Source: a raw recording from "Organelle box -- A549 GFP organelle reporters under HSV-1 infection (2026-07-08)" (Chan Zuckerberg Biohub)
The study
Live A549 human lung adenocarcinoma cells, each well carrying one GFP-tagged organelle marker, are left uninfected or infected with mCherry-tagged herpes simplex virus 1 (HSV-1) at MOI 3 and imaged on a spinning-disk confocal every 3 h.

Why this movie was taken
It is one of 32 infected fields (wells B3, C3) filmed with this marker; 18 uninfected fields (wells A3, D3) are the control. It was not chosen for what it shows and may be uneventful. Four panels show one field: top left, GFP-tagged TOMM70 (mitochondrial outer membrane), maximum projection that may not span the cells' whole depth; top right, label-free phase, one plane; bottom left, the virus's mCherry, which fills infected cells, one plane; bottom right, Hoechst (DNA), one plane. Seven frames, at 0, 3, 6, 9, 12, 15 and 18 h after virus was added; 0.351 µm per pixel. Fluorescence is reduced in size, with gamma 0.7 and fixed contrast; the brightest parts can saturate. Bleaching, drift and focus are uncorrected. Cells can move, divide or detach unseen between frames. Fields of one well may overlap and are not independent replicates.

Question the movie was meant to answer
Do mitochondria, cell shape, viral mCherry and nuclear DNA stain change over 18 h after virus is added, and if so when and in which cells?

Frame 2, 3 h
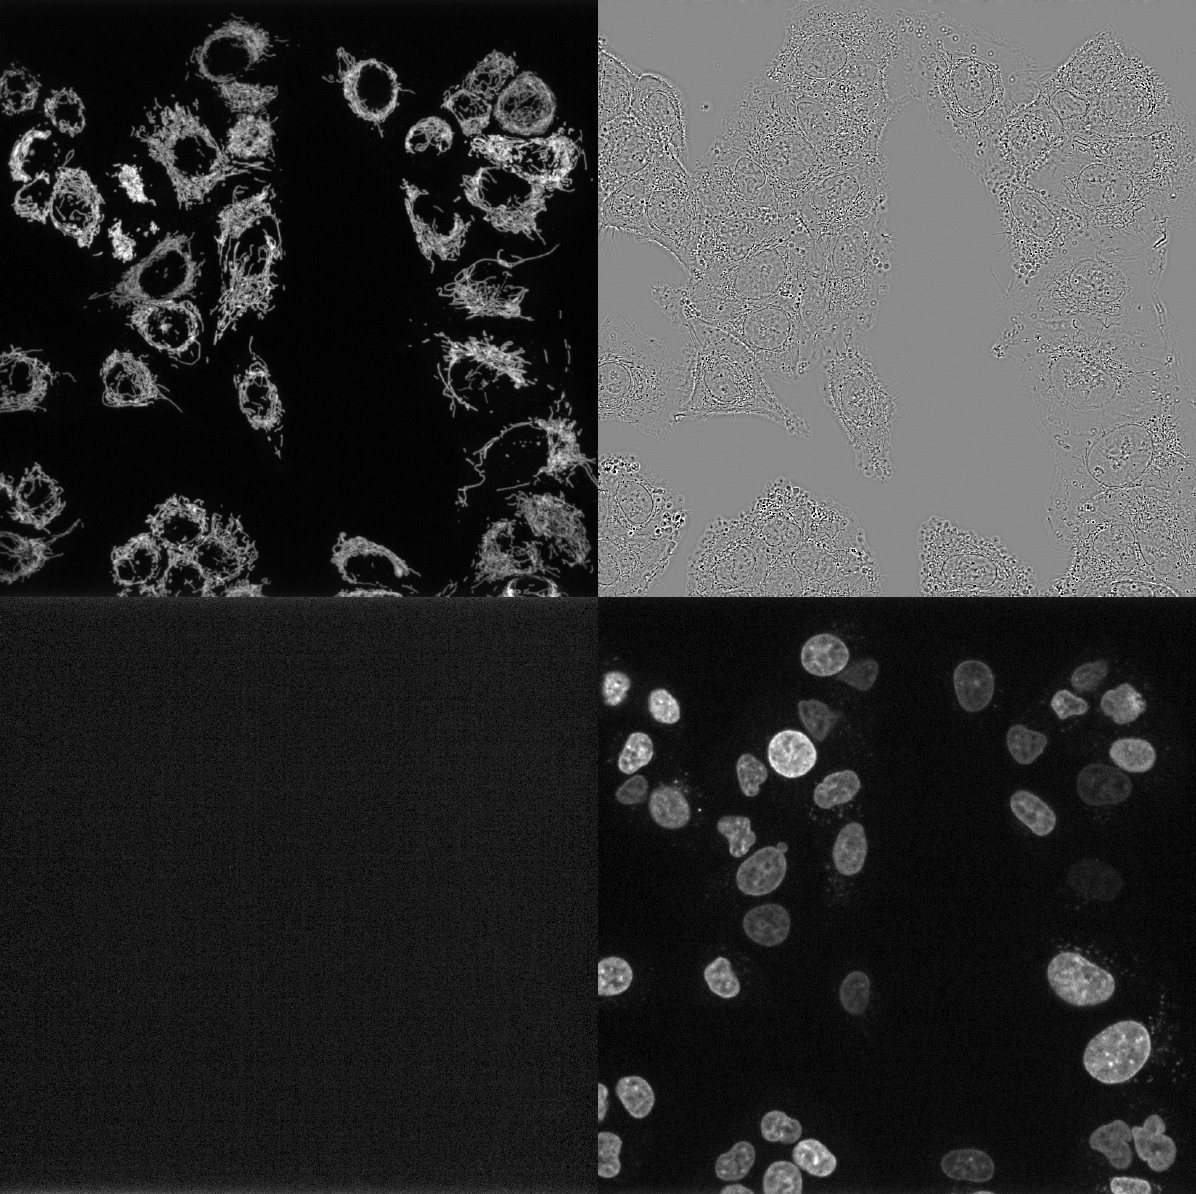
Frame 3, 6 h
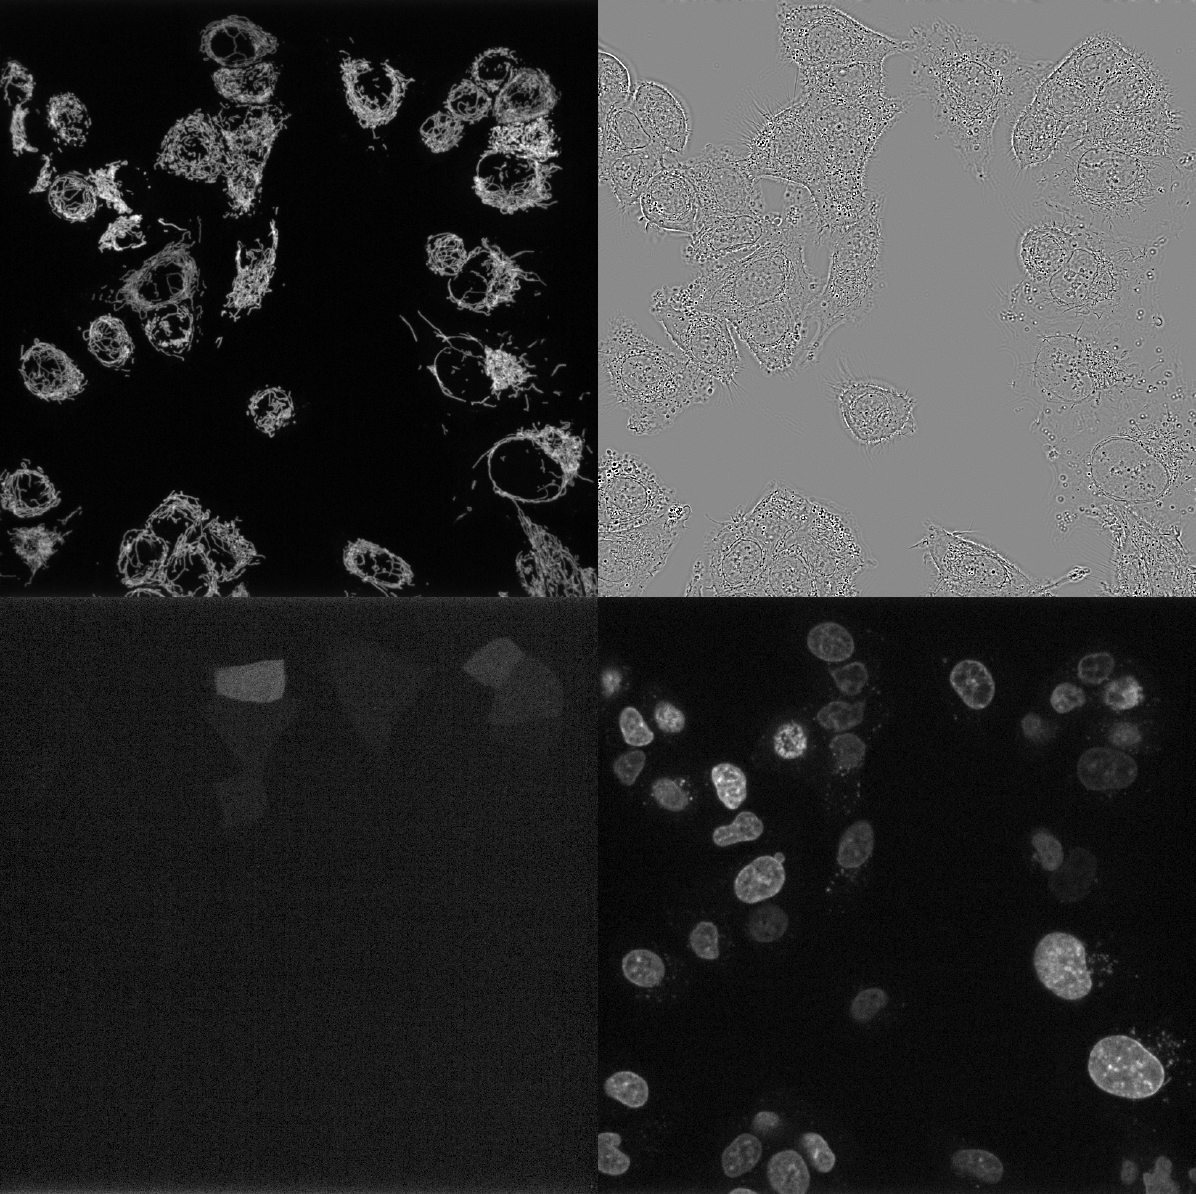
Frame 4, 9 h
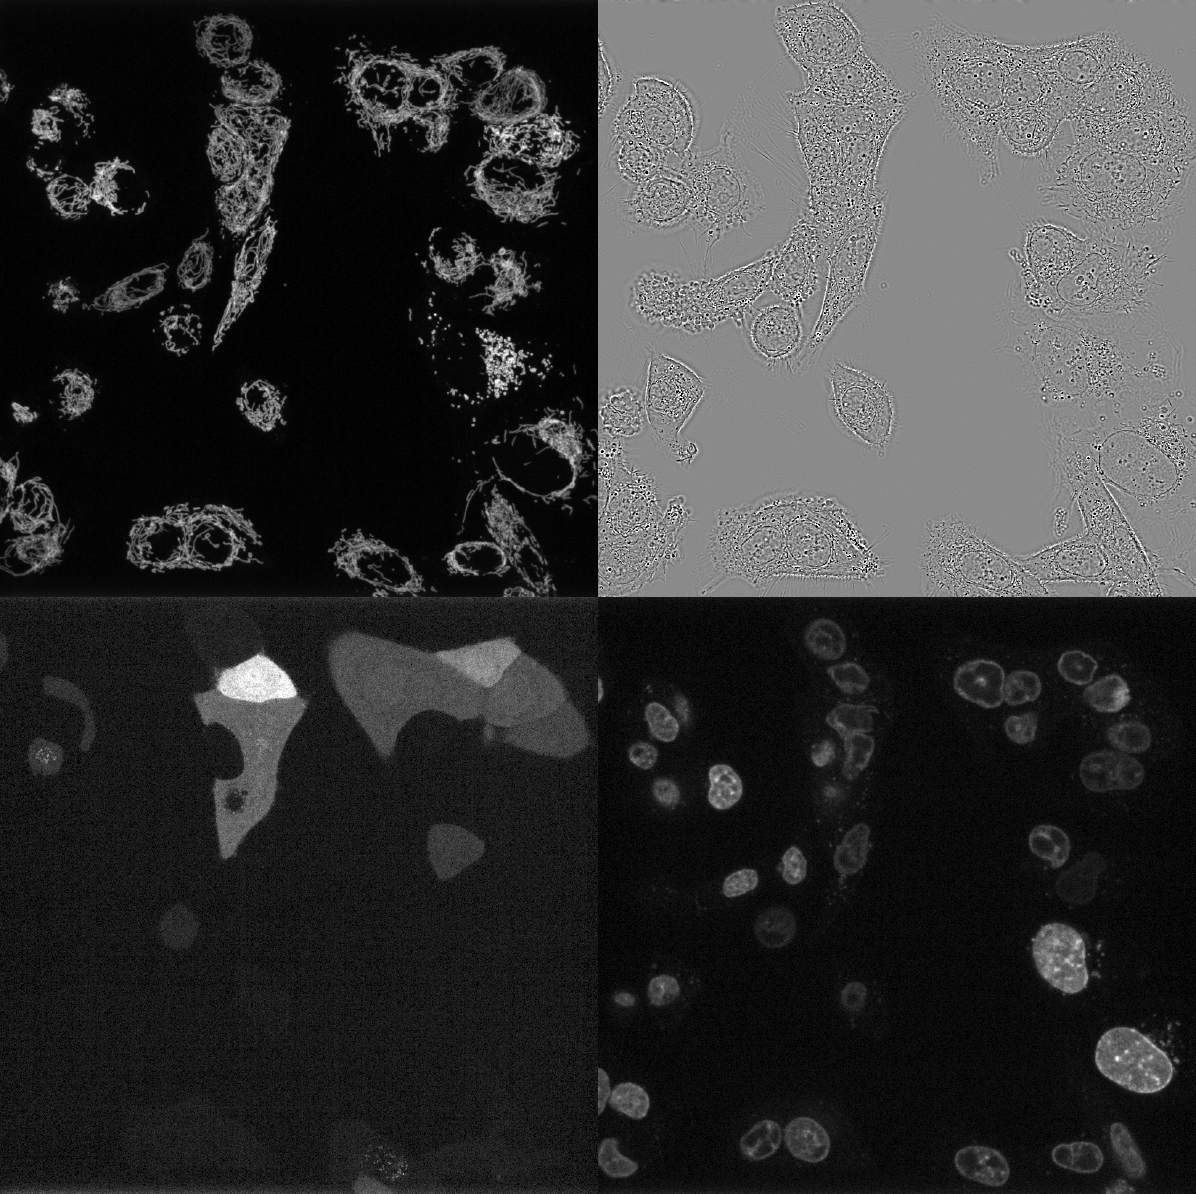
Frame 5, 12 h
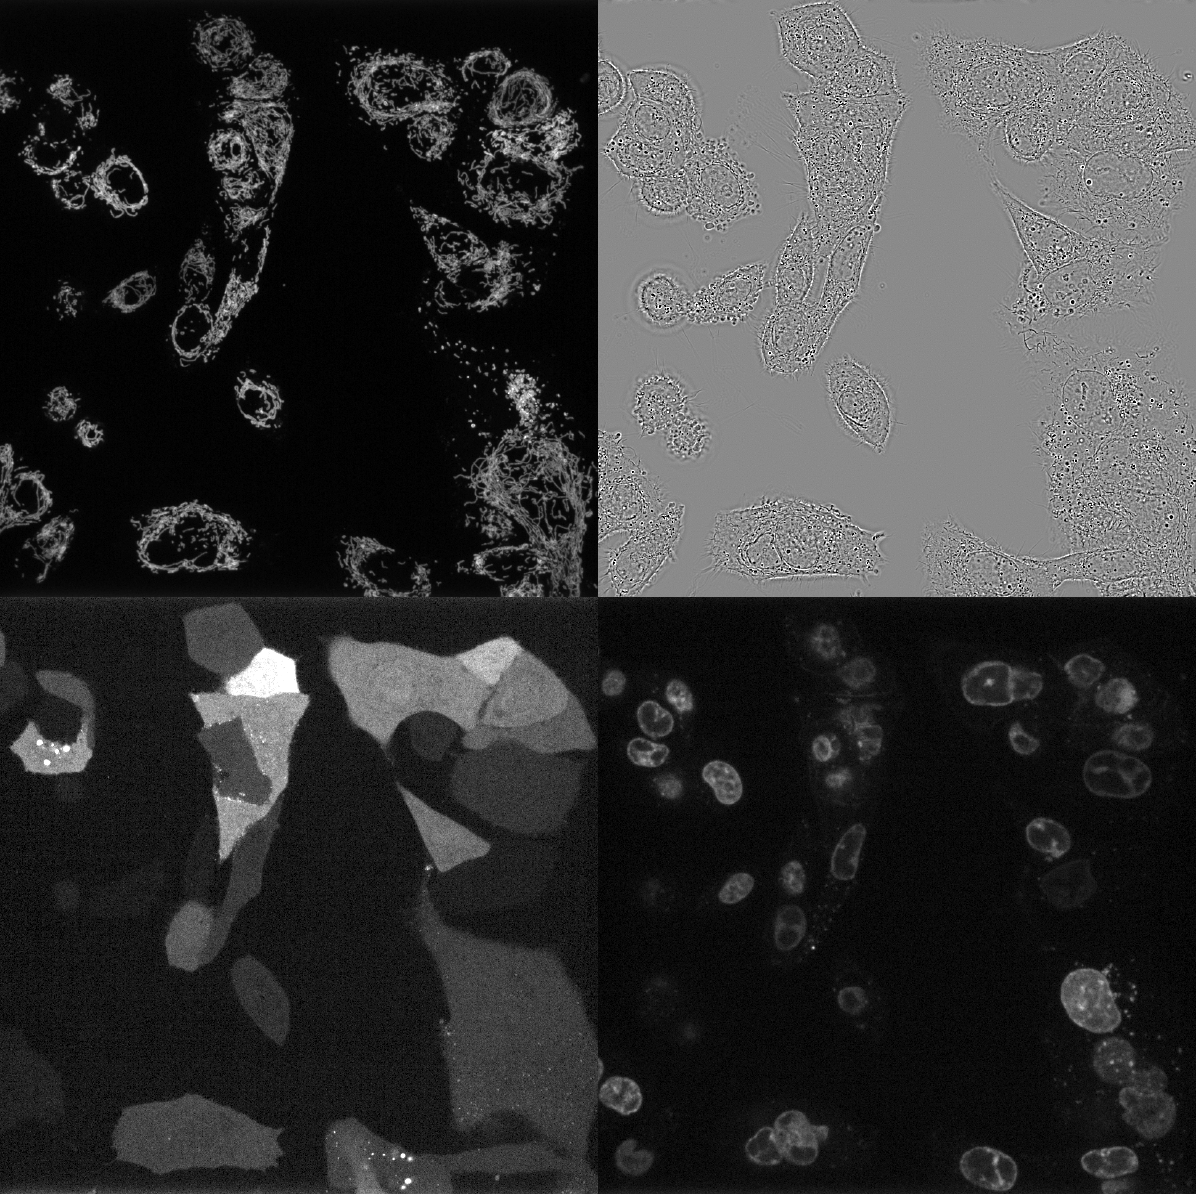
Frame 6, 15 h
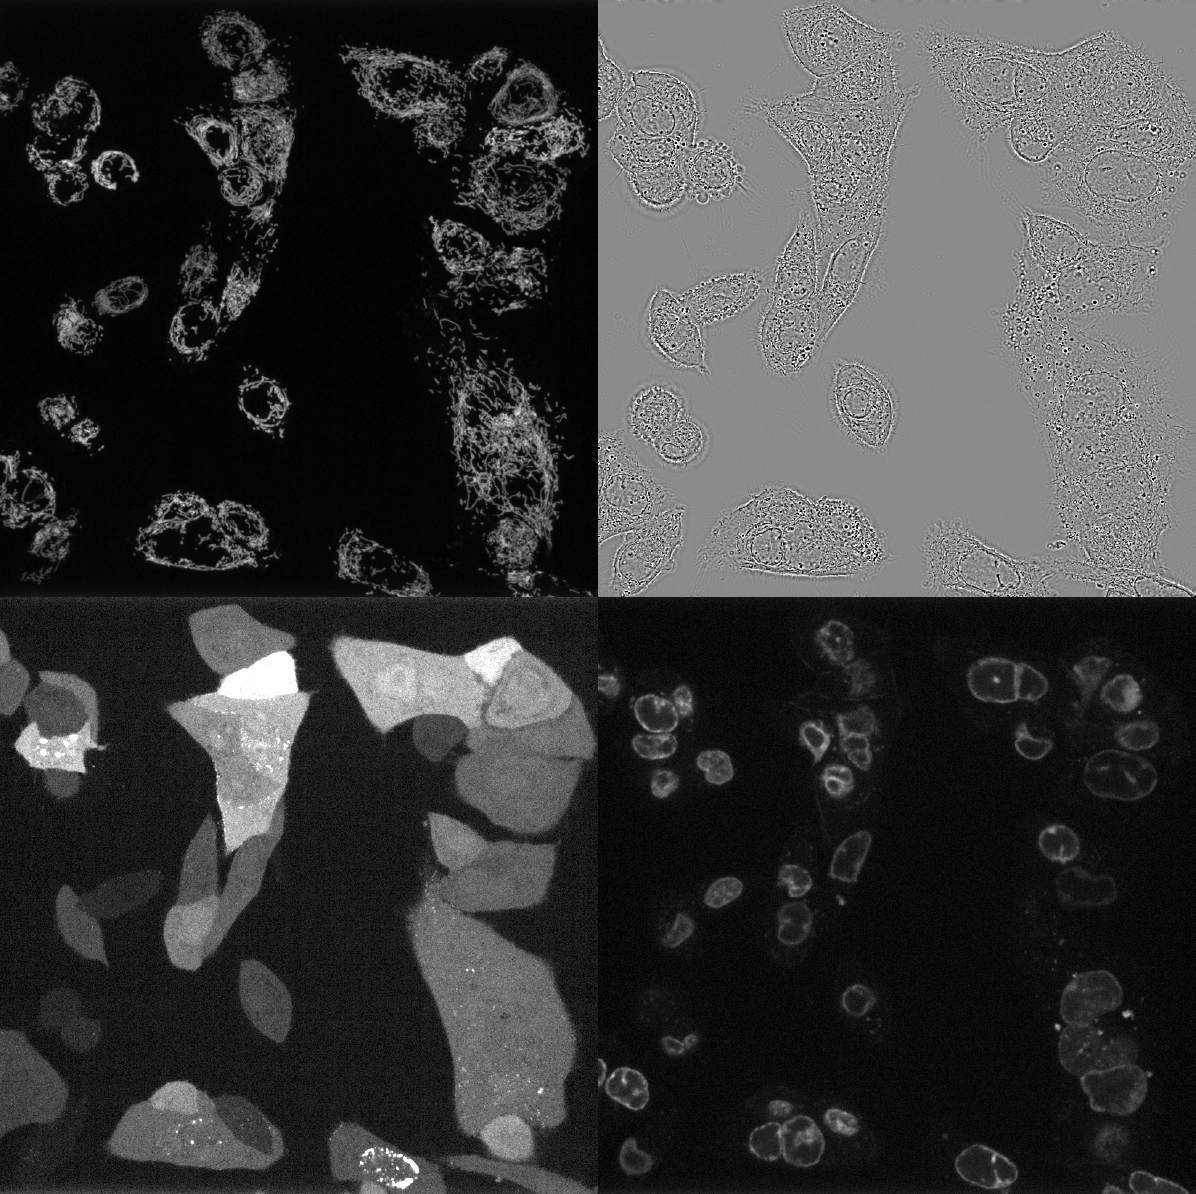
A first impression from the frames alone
Two separated neighbours become one even mCherry territory, then one mitochondrial ring encloses both nuclei. At 6 h a faint mCherry cell and an mCherry-negative cell were separated by open ground. By 9 h their nuclei touched inside one evenly bright area, and by 12 h a single TOMM70 ring enclosed both. Elsewhere in this field overlapping cells can be told apart: the crossing spindle cells at 15-18 h show a distinctly brighter patch where they overlap, and the right-hand pair keeps a crisp border. An even level with no seam therefore favours cytoplasmic continuity. In other work fusion is uncommon for most HSV-1 strains unless the virus carries syncytial mutations, so fusion would say something about this virus stock or cell line. Fusion is an inference, since no membrane is labelled.

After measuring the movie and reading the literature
Two herpes-infected lung cells probably fused
In one of four pairs of touching cells measured in this field, a faintly glowing herpes-infected lung cell and a nearly dark neighbour came to share one even glow and one ring of mitochondria, which suggests fusion, although no cell membrane was labelled.

Three decisive tests could not be run: no membrane is labelled, nothing was bleached, and uninfected cells carry no cytosolic marker. Fusion is therefore inferred, and its viral cause is untested.

What is seen concerns one pair. At 6 h the left cell was faintly mCherry-positive (50-61) and the middle cell was at or barely above background (18-25, against 10). They were not wholly separated by open ground, because a thin lamella of the left cell already reached the island. By 9 h the nuclei touched and cytoplasmic levels were equal within error (427, 425), as they were at 12 h (1055, 1072) and 15 h (1497, 1479).

Equality at 9 h proves little. The same seam test could not then distinguish this pair from the middle-right pair, which later proved separate. From 12 to 18 h the test has power: this pair has no seam in the cytosol above the nuclei, while 3 of 3 other touching pairs in the island do. So 1 of 4 measured pairs behaves as one cytoplasm. TOMM70 signal between the nuclei fell from 821 to 238 between 9 and 12 h, leaving a shared ring.

Some measurements cut the other way. The middle nucleus was 11-12% dimmer than the left at 12 and 18 h. The junction dipped to 0.83 of its flanks at 15 h, when TOMM70 there (379) also matched the weak right rim (357). GFP is a projection and mCherry one plane, so a slanted membrane could be missed.

Each of the 3 other infected movies has at least one merging-like event, from two wells. In B_3_12 some nuclei were clustered beforehand. In C_3_12 the early border contrast is low and a gradient remains. In C_3_13 levels converged from ninefold to about 10%, but part of a border and two mitochondrial groups remained. Seamless pairs at 12 h were 4/23, 12/39, 7/26 and 2/20, did not climb steadily, and include binucleate cells. Clumped nuclei did not clearly separate infected (21/171 to 31/161) from control (15/108 to 16/146), and an uninfected binucleate cell also has one ring.

I put fusion of this pair at about 80% and a viral cause at about 65%. The chief rival is two separate cells with matched levels and a hidden border; overlap and division fit poorly.

No paper comes with the data. Nearest opened is PMC10675736, where HSV-1 isolates differ in fusing Vero cells; fusion is otherwise described as rare (PMC5962101). What remains new is the live A549 setting with mitochondria, and a caution that reporter onset may come from a neighbour.

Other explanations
1. Separate cells with matched mCherry and an unresolved border (about 0.13). For: M-R passed the same seam test at 9 h yet proved separate; border contrast can be low. Against: the L-M match lasts to 15 h and no seam appears at 12-18 h, when 3 of 3 other pairs show one.
2. L overlapping an mCherry-negative M (about 0.03). Against: M's nucleus is 88-96% as bright as L's at 9-18 h in a single plane, while B, not expressing at 9 h, appears dark.
3. Division or failed cytokinesis (about 0.01). Against: both nuclei are present and apart at 0-6 h.
4. A bridge or limited pore without full fusion (about 0.03). For: would also equalise mCherry; C_3_13 may be such a case. Against: in L-M the mitochondrial partition is lost.
5. Real fusion but not caused by the virus (about 0.15 overall). For: uninfected A549 include binucleate cells with one mitochondrial ring; clumped nuclei change similarly, infected 21/171 to 31/161, control 15/108 to 16/146. Not excluded.
6. Image artefact: GFP is a maximum projection, so a ring could hide a mitochondrial layer above or below the plane; mCherry and Hoechst are single planes, so a slanted membrane could be missed; strip averaging (11 px, 3.9 µm) can blur an oblique seam. The same averaging did reveal the other seams. Saturation is excluded for L and M.

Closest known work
Nearest: PMC10675736 (opened). HSV-1 isolate HB94 causes strong fusion with closely gathered nuclei; HN19 only a small portion. Same: HSV-1 syncytia, gathered nuclei. Different: fixed Vero cells, MOI 0.01, 24 h, ZO-1 stain. Left as new: only the setting, i.e. live A549 at 3 h steps with reporter equalisation and mitochondria in the same cells.
- PMC5962101 (opened): fusion rarely occurs in HSV-1 infection; gB, gK, UL20 and UL24 variants are syncytial; a gB mutant prefers to fuse with uninfected neighbours; PTP1B matters. Fixed, mainly Vero.
- PMC10535440 (opened): UL24 mutants form syncytial plaques in Vero.
- PMC13556964 (opened): review of syncytium-forming HSV-1.
- PMC9262197 (opened): HSV-1 elongates and branches mitochondria; different subject.
- PMC3698045 (opened): HSV-1 in A549; no match for syncytia or fusion.
- PMC12499918 (search result only): HSV-1 evolves syncytial plaques in Vero culture.

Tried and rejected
- Nuclear clump counts: no clear infected-control separation.
- Near versus far nuclear mCherry similarity: near 10-62%, far 4-9% within 0.15 log2 units; near pairs include split and binucleate nuclei.
- Seamless-pair count: does not rise with time and cannot exclude binucleate cells.
- Seam test at 9 h: no power against M-R.
- Second fusion with U: rejected; it looked merged only in a clipped display.
- Fully open ground at 6 h: rejected in part.
- Ring as proof: rejected; also in an uninfected binucleate cell.
- Dilution of the brighter cell in C_3_13: not shown, an unrelated cell dimmed as much.

